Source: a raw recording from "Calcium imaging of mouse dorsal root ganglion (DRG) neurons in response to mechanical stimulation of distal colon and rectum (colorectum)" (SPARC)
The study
The authors remove the colorectum with its nerves and dorsal root ganglia (DRG) still attached, keep it in warm Krebs solution (32–34°C), stimulate the colorectum mechanically and chemically, and image the ganglia to characterise its sensory neurons and map them across spinal levels.

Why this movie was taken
It is one of many recordings, of ganglia from T12 to S1. This one is the T12 DRG of a female mouse, 21.7 weeks, zymosan group. VGLUT2 sensory neurons express GCaMP6f (brighter when calcium rises). The stimulus, read from the file name, is probably graded colorectal distension (15 to 60 mmHg); onset times are not recorded. 'Lyr2' may mean a second focal layer (unsure). Top: widefield fluorescence, reduced in size. Bottom: same field, aligned, each spot's rise over its baseline relative to its surroundings (black none, white 4%), lightly smoothed; it hides field-wide changes, and movement, focus shifts or debris can light it up. 175 frames, 0–34.8 s, one in 12 kept, so brief events may be missed. Scale not recorded. Only a small share of the neurons serve the colon. The recording was not chosen for its content and may be uneventful.

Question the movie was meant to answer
Do any cells in this ganglion change calcium during the recording, and if so which, when and for how long?

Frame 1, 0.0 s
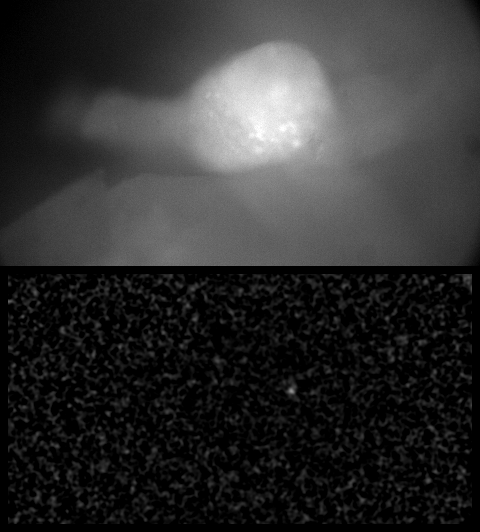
The T12 dorsal root ganglion holds the cell bodies of pseudounipolar sensory neurons, each sending one axon branch to the periphery and one to the spinal cord. At this level, a few probably reach the colorectum through the splanchnic nerves. Stretch of the gut wall opens mechanosensitive channels in their endings. The resulting spikes travel along the axon and can invade the soma, where voltage-gated channels admit calcium and GCaMP6f brightens; it dims over roughly a second or less once firing stops. Distension would test which somata are recruited and at what pressure. Zymosan, a yeast wall extract, is used in other work to sensitise colorectal afferents.

The ganglion bulges from its nerve or root, which leaves as a dimmer trunk on one side. A cluster of bright somata stands out near one margin; their steady brightness may reflect high indicator expression, shallow position or raised resting calcium, and does not by itself mean firing. Most of the ganglion is at baseline, with only noise in the change map. The exception is one soma-sized spot within the bright cluster, already modestly raised. It may be a neuron firing spontaneously or recovering from earlier activity, but a slight shift of a bright cell could look the same; later frames must decide.

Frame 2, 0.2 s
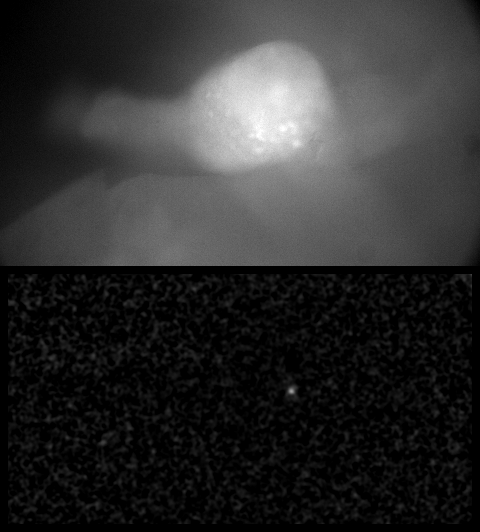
The one candidate neuron, in the bright cluster near the ganglion margin, still holds its modest signal above baseline. The spot is in the same place, about as bright, and now a little rounder and more compact. Because it persists at soma size while the speckle around it reshuffles and weakens, random noise is an unlikely cause.

If this is calcium, the soma is probably either still receiving spikes or only beginning to clear an earlier load. GCaMP6f releases calcium over a few hundred milliseconds, and pumps and mitochondria remove it from a large soma more slowly, so 0.2 s is too short to tell these apart. A small, steady displacement of a bright cell relative to the baseline image could also look like this.

No neighbouring soma has joined it, and the nerve trunk shows only noise. Nothing yet suggests a recruited group of afferents, or links this cell to the colorectum.

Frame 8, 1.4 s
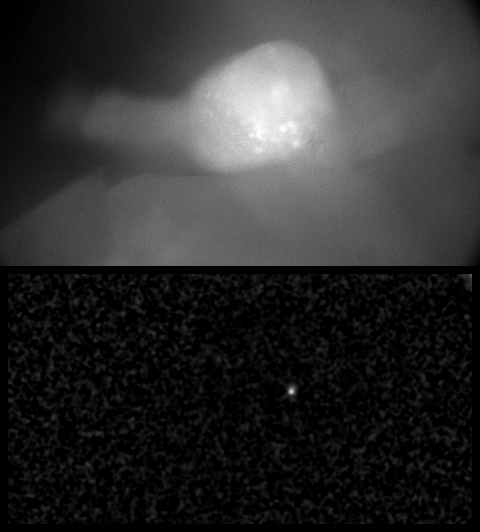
The candidate neuron is now gaining calcium. Its soma holds roughly steady until about 0.6 s, climbs quickly to 1.0 s, from a little over half of the 4% scale to near four fifths, and then sits close to that level to 1.4 s. This argues against the recovery I suggested earlier, since a cell clearing an old load should dim over this second.

A soma that already carries a load, gains more within about 0.4 s and then keeps it is probably receiving repeated spikes: a short burst admits calcium through voltage-gated channels faster than pumps and mitochondria remove it, and continued firing then holds the level. A single spike would more likely give a quick rise and then a decay, although individual steps could be lost in the sampling.

The equally bright neighbouring somata stay at baseline, which makes a shared tissue shift less likely, but a local focus change remains possible. Nothing shows whether gut stretch is driving this cell. Low ongoing firing, perhaps favoured by zymosan sensitisation, would look the same. With only one soma changing, there is no sign of wider recruitment.

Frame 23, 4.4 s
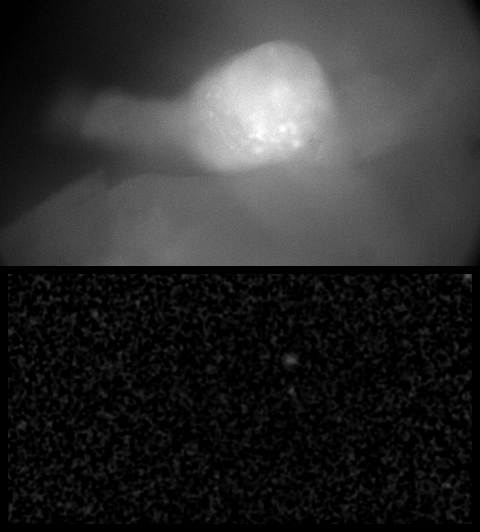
The first neuron is now clearing its calcium, while a second soma may be starting to respond. The first cell keeps its high level until about 1.8 s, then fades, with one brief hold near 2.4 s, to barely above the speckle by 4.0–4.4 s. This rise and fall, confined to one soma, makes a fixed displacement unlikely and favours a real calcium transient, though not conclusively.

The signal falls by about two thirds every 2 s, slower than the second or less I gave at the start. Firing probably tapers off rather than stopping abruptly, or pumps and mitochondria clear a larger load slowly.

From about 4.2 s a broader, weaker signal, roughly a third of full scale by 4.4 s, appears deeper in the ganglion body, outside the bright cluster. Its spread suggests a soma below focus, its light blurred by tissue. So few frames cannot confirm it as activity. The two cells' staggered timing gives no sign of synchronous recruitment, although afferents with different thresholds or adaptation could also respond out of step.

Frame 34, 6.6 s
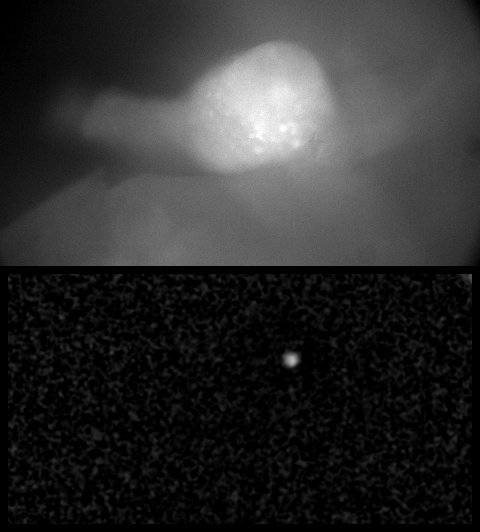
The second neuron, in the ganglion body outside the bright cluster, is now clearly loading with calcium. Its signal stays weak until about 4.8 s, then climbs step by step to roughly 70% of the 4% scale at 6.6 s, always in the same place. That turns the earlier tentative candidate into a probable response, and a local focus drift is less likely because its surroundings stay at baseline.

A rise lasting nearly 2 s suggests sustained or accelerating firing, with each spike adding calcium before the last load is cleared. The patch is rounder and better defined than before but about twice as wide as the first cell's, so it could be a larger soma or one blurred by overlying tissue; its depth remains unproven.

The first neuron has meanwhile sunk almost to the noise, keeping only a faint residue, under a fifth of its peak. The two cells are therefore probably driven independently, perhaps one adapting as another is recruited, but without stimulus timing neither can be tied to distension.

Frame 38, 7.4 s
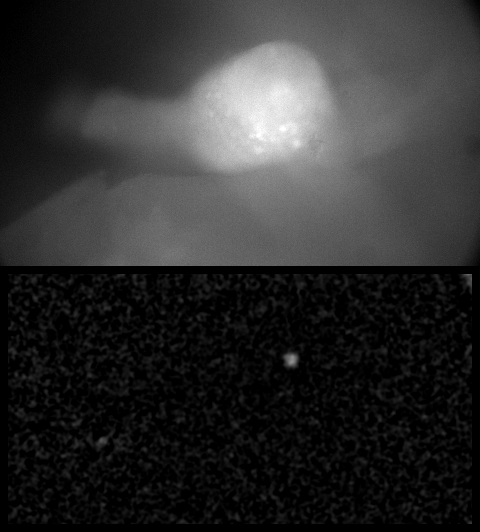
The second neuron has probably stopped gaining calcium and is starting to clear it. Its soma stays near its high level until about 7.0 s, then dims from roughly 70% to a little over half of the 4% scale by 7.4 s, without moving. Calcium removal by pumps and mitochondria now seems to outpace entry, as expected if firing has slowed or stopped. The drop is still small, and a slight focus change could contribute, so later frames must confirm it. If it holds, this cell repeats the first neuron's pattern of a gradual rise then a fall, again in one soma with its neighbours at baseline.

A faint new spot builds from 7.0 s, but it lies outside the ganglion, at a notch in the edge of the adjacent tissue. No sensory soma is expected there, so slight movement of that edge is more likely than a third responder. The first neuron's residue is now hardly distinguishable from baseline.

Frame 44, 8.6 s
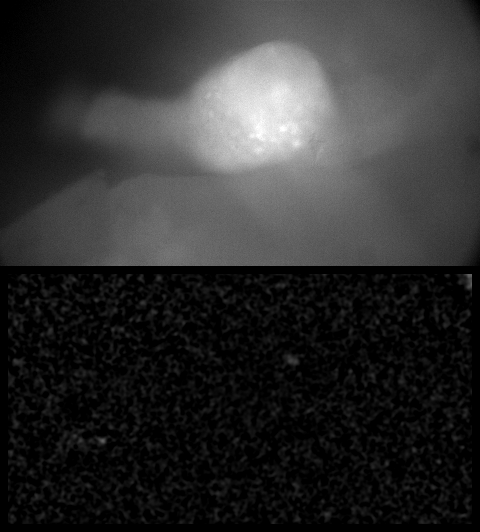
The second neuron is now clearing most of its calcium, confirming the decline that was tentative at 7.4 s. Its soma holds near half of the 4% scale until about 7.8 s, then dims progressively to roughly a quarter by 8.6 s, in the same place. Entry has probably fallen well below removal by pumps and mitochondria, as when firing slows or stops. The brief hold before the steeper fall hints at a few late spikes, though it is close to the noise.

The whole response has lasted over 4 s, with a gradual rise and fall like the first neuron's. Brighter somata, which would reveal tissue movement most readily, stay at baseline, so a calcium transient remains the best reading. A short afferent burst or spontaneous firing could each produce it.

The spot outside the ganglion persists and at times spreads along the tissue edge, which strengthens the case for movement there. No third neuron has responded.

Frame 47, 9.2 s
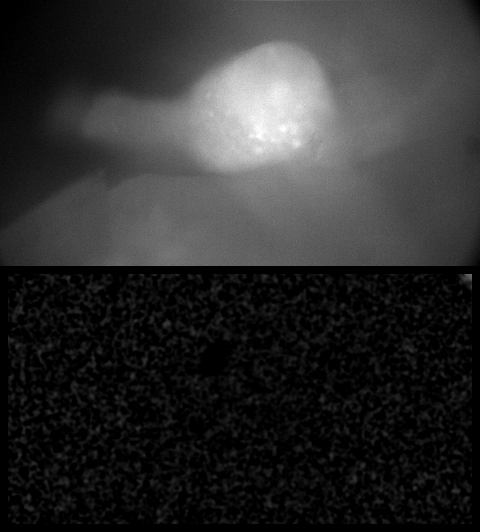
The second neuron has cleared almost all of its calcium. Its soma is faintly visible at 8.8 s and nearly lost in the speckle by 9.0–9.2 s, though a residue of roughly a tenth of its peak seems to remain, so the response has lasted about 5 s, from 4.2 s. Calcium fell by about two thirds every 1.4 s once the decline began, so pumps and mitochondria have probably removed most of the spike-driven load, although a few residual spikes could be hidden in the noise. With both responders now quiet or nearly so, the ganglion does not show the sustained recruitment that would be expected of slowly adapting afferents during a held distension, if one is under way.

The signal along the adjacent tissue edge also fades by 9.2 s, consistent with that tissue shifting and settling back. Meanwhile a patch near the nerve-side shoulder of the ganglion falls below its baseline, beginning at 9.0 s and widening by 9.2 s. It is larger than the responding somata and appears quickly, so passing debris or a local focus change is more likely than several neurons losing calcium together.

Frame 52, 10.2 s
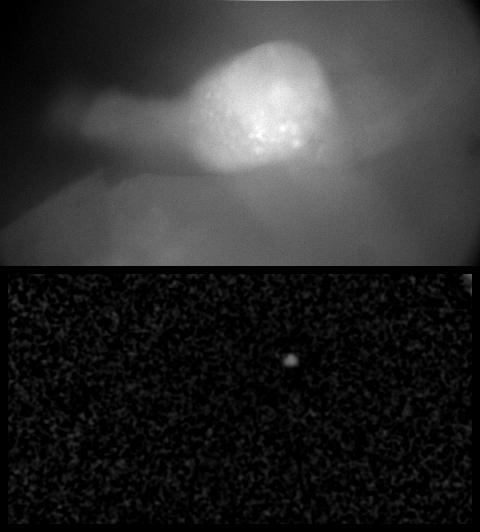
The second neuron, in the ganglion body outside the bright cluster, is loading with calcium again. No clear signal is left there at 9.6 s. A faint one appears at 9.8 s, strengthens at 10.0 s and reaches nearly half of the 4% scale by 10.2 s, becoming rounder and soma-sized.

The signal returns to the same spot, far closer than one soma width, so the same cell is probably firing a second time, about 5.6 s after its first onset. The stepwise gain over about 0.4 s suggests a short train of spikes opening voltage-gated calcium channels, and it is steeper than this cell's earlier climb of nearly 2 s. A little calcium left from the first response may still have been present when the new spikes arrived. The brighter clustered somata stay at baseline, which argues against tissue movement, but the later decay must confirm a transient.

The dimmed patch near the nerve-side shoulder had nearly gone by 9.4 s and was lost by 9.6 s, which supports passing debris or a brief focus change over neuronal calcium loss.

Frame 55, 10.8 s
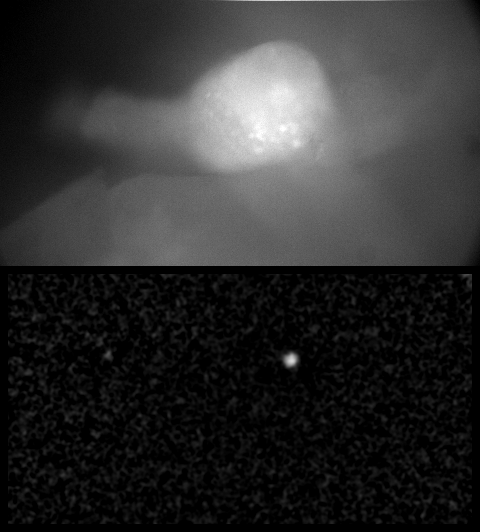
The second neuron is still gaining calcium, but more slowly. Its signal rises from nearly half of the 4% scale at 10.2 s to roughly two thirds at 10.4 s and about three quarters by 10.6 s, then edges only slightly higher by 10.8 s. Spikes are probably still admitting calcium through voltage-gated channels, while removal by pumps and mitochondria catches up as the load grows; a falling firing rate would flatten the rise in the same way.

The soma stays in place and becomes rounder and sharply bounded while its neighbours remain at baseline, so a calcium response is now much more likely than noise or tissue movement. Its level already exceeds the peak of its first response, and it got there in about 1 s instead of over 2 s. Since depth and indicator are the same for one cell, a denser spike train is the likeliest reason, though calcium handling altered by the first load could contribute.

A faint spot at the nerve trunk's edge appears at 10.6–10.8 s. Slight edge movement or noise is more likely there than axonal calcium.

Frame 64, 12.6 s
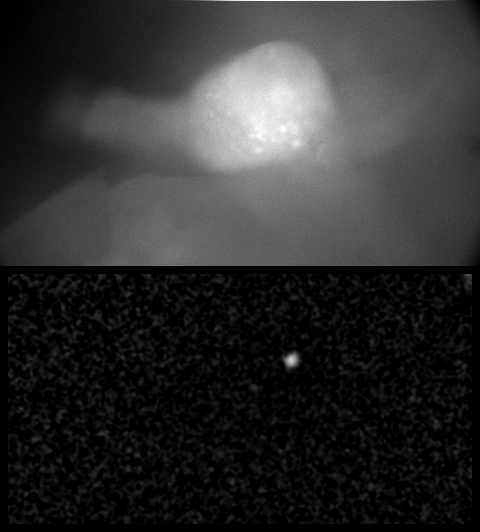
The responding soma in the ganglion body is now holding its calcium at a plateau, with entry and removal probably in balance. Its signal stays near four fifths of the 4% scale from 10.8 to 12.6 s, in the same place and with only noise-level changes in outline. Because the level sits below the top of the scale, display clipping does not explain the flat top.

The earlier responses, including this cell's own first one, began falling within about a second of their peaks, so nearly 2 s without decay suggests that spikes are still arriving at a fairly steady rate. Slow release from internal stores could also help hold the level. A slowly adapting stretch afferent could behave this way during a held distension, but so could steady spontaneous firing, and a lasting local displacement is not fully excluded until the signal falls.

The spot at the nerve trunk's edge is gone by 11.2 s, which fits noise or brief movement rather than axonal calcium. From about 11.8 s a very faint signal, under a fifth of full scale, lingers at the inner edge of the bright cluster; it may be another soma starting to respond, but is too weak to count yet.

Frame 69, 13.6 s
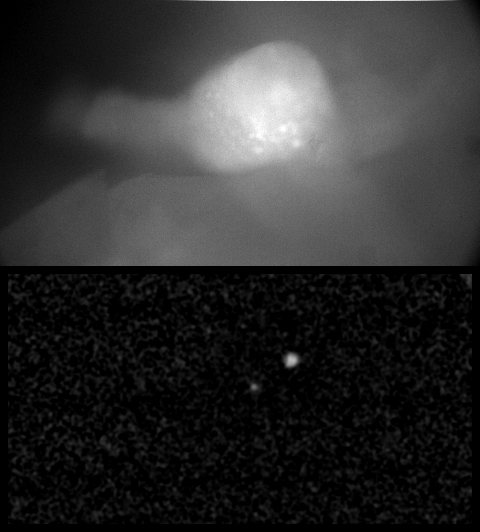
A further soma is probably starting to load calcium while the neuron in the ganglion body remains active. The newcomer lies at the inner edge of the bright cluster. It is barely above the speckle at 12.6 s, then strengthens gradually in one place to roughly 40% of the 4% scale by 13.6 s. That slow gain suggests low-rate firing, with each spike adding calcium before the last load is cleared. Its patch is smaller than its neighbour's, perhaps a smaller soma or only the brightest part of a weak signal. Because it borders bright cells, slight local movement remains possible.

The established responder dims only slightly, to roughly three quarters of scale, so entry still nearly matches removal about 3 s after its rise ended. Overlapping activity could reflect a shared stimulus recruiting afferents with different thresholds, or coincident spontaneous firing.

The tissue notch outside the ganglion flickers faintly again around 13.2–13.4 s, consistent with its earlier movement.

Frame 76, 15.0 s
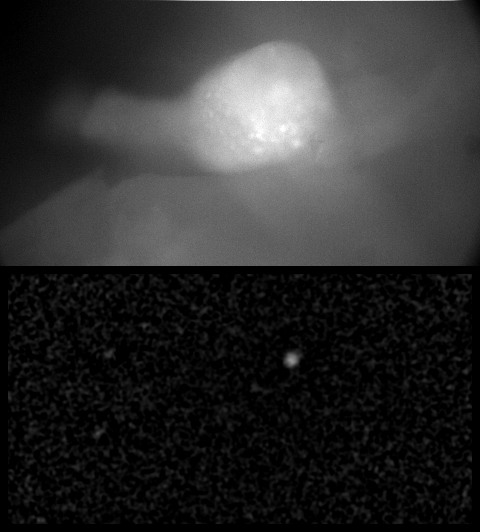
The neuron in the ganglion body is now slowly losing calcium, while the weaker soma at the inner edge of the bright cluster has finished a rise and fall. The weaker soma peaks at 14.0 s at a little over half of the 4% scale, falls from 14.4 s and is almost lost in the speckle by 15.0 s. Its slow gain and faster fall, about 3 s in all, fit a few accumulating spikes followed by prompt clearance. Its peak of about 3% is several times the noise and more than any slight movement of the ganglion could produce there, so this is very likely a third neuron's calcium response.

The stronger neuron falls from about three quarters to nearly 60% of scale. A decline this gradual suggests that its firing is tapering, as in an adapting afferent, with residual spikes partly offsetting removal by pumps and mitochondria.

Faint spots flicker at 14.8 s on the nerve trunk's edge and at the tissue notch; local edge movement is likelier than axonal calcium.

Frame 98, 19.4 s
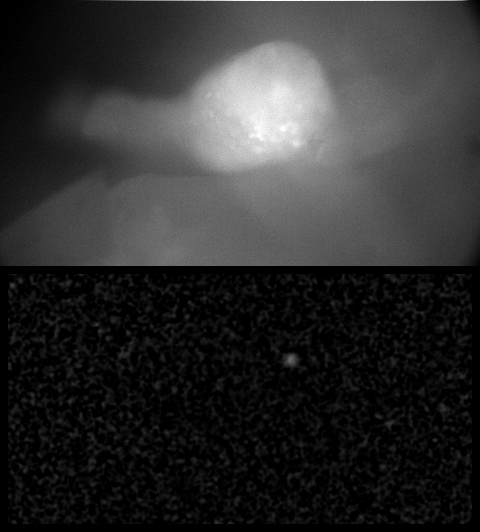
The neuron in the ganglion body is still losing calcium, but very slowly. Its signal falls from nearly 60% of the 4% scale at 15.0 s to about 40% by 19.4 s, with a near-hold around 18.0 s that is within the noise. After its first response this same soma went from about half of scale to almost nothing in little more than a second, so if it clears calcium at a similar rate now, spikes must still be arriving at a gradually falling rate. Slow mitochondrial release of calcium stored during the longer load could give a similar tail.

The response has now lasted over 9 s, the longest so far. That would suit a slowly adapting afferent, but a slow spontaneous discharge remains possible. The weaker soma beside the bright cluster stays at baseline, and no other neuron joins.

A brief streak at 16.8 s lies off the ganglion, where no soma is expected. Faint flickers at the trunk's edge and the tissue notch near 18.0 s probably reflect slight movement of those edges. The neuron follows none of these, so its signal is probably calcium.

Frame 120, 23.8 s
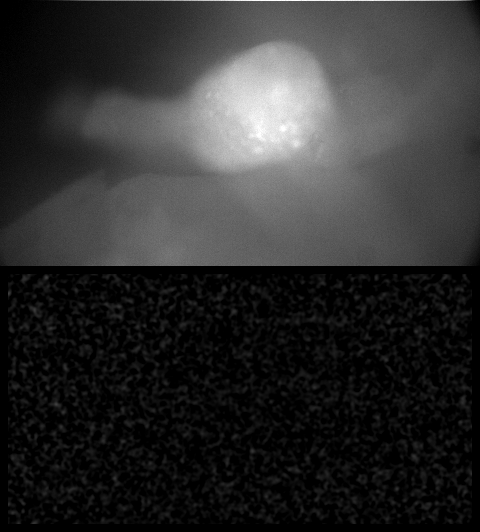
The neuron in the ganglion body has cleared nearly all its calcium, ending the longest response so far at about 12 s, and the soma at the inner edge of the bright cluster then responds again. The body neuron's decline steepens after about 19.2 s: the signal had taken over 4 s to fall from 60% to 40% of scale, but now drops to barely above the speckle by 20.8–21.6 s, leaving only a trace up to about 23.8 s. That final fall, about two thirds every 2 s, is nearly as fast as after its first response, so its firing has probably stopped, leaving removal by pumps and mitochondria unopposed. Mitochondria that had been releasing stored calcium and then emptied could give a similar shape. An adapting afferent, the end of a distension or the end of spontaneous firing all fit.

The inner-edge soma gains calcium abruptly between 21.8 and 22.0 s, to nearly 40% of scale, holds about a third until 23.0 s and is gone by 23.6 s. It is the same place as the response that peaked at 14.0 s. The sharp onset suggests a short burst, and the hold a few more spikes before clearance. The ganglion is now almost at baseline.

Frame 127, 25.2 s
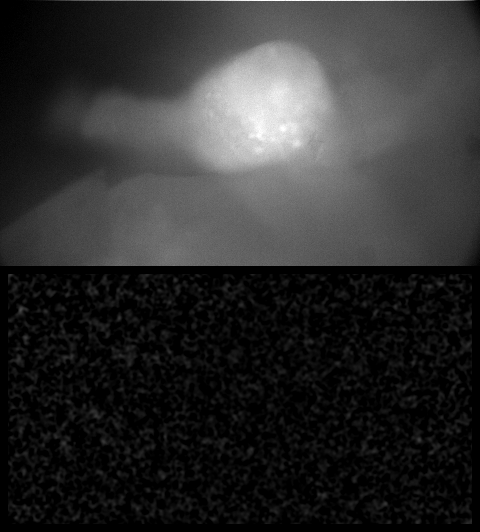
The ganglion's sensory neurons stay at resting calcium, with no soma rising above the speckle from 23.8 to 25.2 s. None of the earlier responders fires again strongly enough to show, including the long-lasting neuron in the ganglion body, which has now been quiet for over 3 s. Any ongoing spikes must be too few for their calcium to build up before pumps and mitochondria remove it, although the sampling could miss a single brief transient. This would fit the gap after a distension, or a held distension to which these cells have adapted, but pauses in spontaneous firing would look the same.

The only departure is a small spot on the nerve trunk's edge, faint at 24.2 s, clearer at 24.4 s and gone by 24.8 s. It lies where similar flickers appeared before, and no soma responds with it, so slight edge movement remains likelier than axonal calcium.

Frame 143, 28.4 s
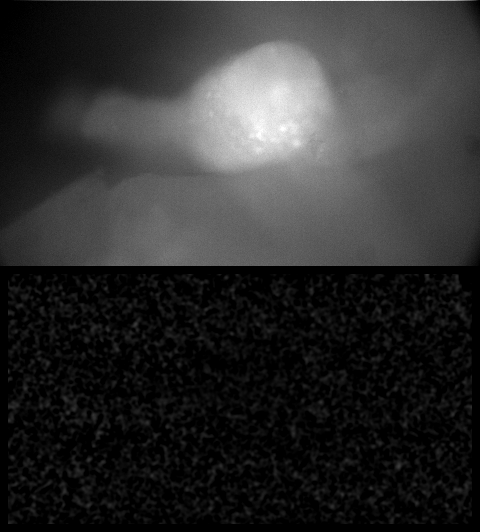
The ganglion's sensory neurons remain at resting calcium, with no soma rising above the speckle from 25.2 to 28.4 s. The long-lasting neuron in the ganglion body has now been quiet for nearly 7 s, and the inner-edge soma for nearly 5 s since its second response ended. Earlier in the recording, one cell or another was active almost without a break, with gaps of no more than about a second, so activity has dropped. A distension that has ended, or one to which these afferents have adapted, would fit; so would a chance lull in a few spontaneously firing cells. Sparse single spikes could still go undetected, and a small rise shared by the whole ganglion would be hidden in this map.

The only flicker above noise is at the tissue notch outside the ganglion, at 26.2 s. It is gone by 26.8 s, consistent with the movement seen there before.

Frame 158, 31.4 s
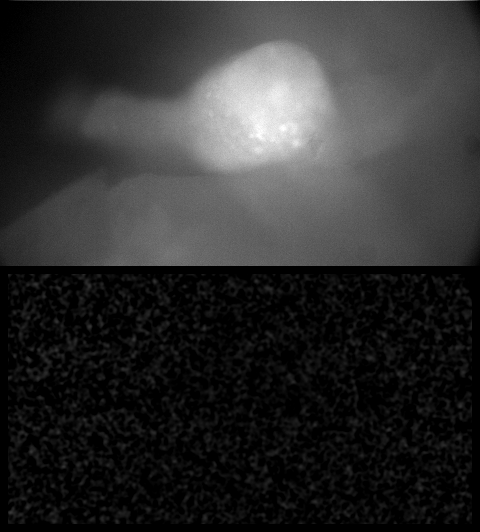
The ganglion's sensory neurons stay at resting calcium from 28.4 to 31.4 s, and no soma rises above the speckle in the ganglion body or the bright cluster. The long-lasting neuron has now been quiet for nearly 10 s, almost as long as its own response lasted. If distension were stepping up to higher pressures now, stretch-sensitive afferents that had fired earlier would be expected to fire again, so a fresh step strong enough to drive these cells is unlikely in this interval. A finished stimulus, adapted endings or a pause in spontaneous firing remain equally possible, and sparse single spikes could still be missed.

The tissue notch outside the ganglion flickers faintly at 29.4 and 30.0 s, and very weakly at 30.8 s. No soma changes with it, so small movements of that edge continue without producing false responses in the ganglion at these moments.

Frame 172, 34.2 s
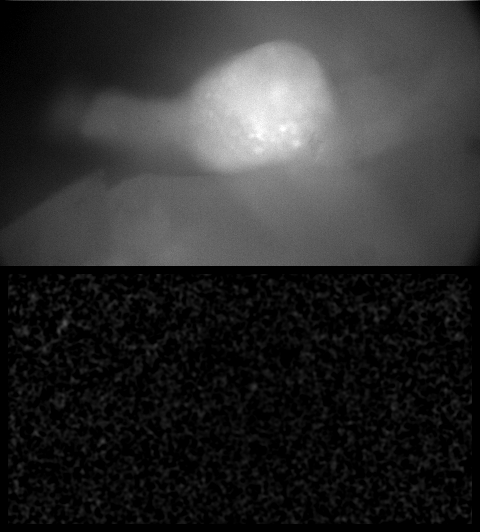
The ganglion's sensory neurons remain at or near resting calcium to 34.2 s. The long-lasting neuron in the ganglion body has now been quiet for more than 12 s, slightly longer than its own response. At 34.0–34.2 s a faint signal, about a fifth of full scale, returns at the soma on the inner edge of the bright cluster. It lies exactly where that cell responded twice before, so it may be starting to fire again, but two frames this weak cannot settle it. The tissue notch flickers weakly at 31.8 and 32.4 s, and another faint signal at 34.2 s lies off the ganglion, where no soma is expected; neither suggests neuronal calcium.

So far, the recording shows five single-soma transients in three neurons: one in the cluster neuron, two in the body neuron and two weaker ones in the inner-edge soma, the last ending near 23.4 s. Their staggered timing fits a few afferents with different thresholds and adaptation rates, or independent spontaneous firing. Without stimulus timing, none can be assigned to the colorectum or to zymosan sensitisation.

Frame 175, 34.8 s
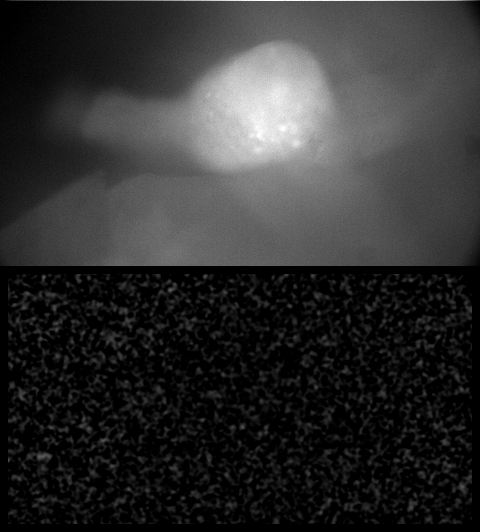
Most of the ganglion's sensory neurons end the recording at resting calcium, but the soma at the inner edge of the bright cluster may be weakly active again. Its faint signal, just under 1% above baseline, persists in the same place to the end. That is stronger than chance fluctuations elsewhere in the ganglion over the same second, so a few sparse spikes are possible, but it is far below this cell's earlier responses and the recording stops before it can grow or fade. The tissue notch flickers again at 34.4–34.6 s. The speckle strengthens at 34.8 s across the field, including where there are no neurons, so it reflects measurement noise rather than calcium entry.

The long-lasting neuron has now been silent for about 13 s. Any remaining spikes in that cell and the cluster neuron are probably too sparse for calcium to build up against pumps and mitochondria. Clear activity was therefore confined to three somata, within the first 24 s. The late quiet fits a finished stimulus, adapted endings or a lull in spontaneous firing, and nothing here shows which, or whether any responder supplies the colorectum.

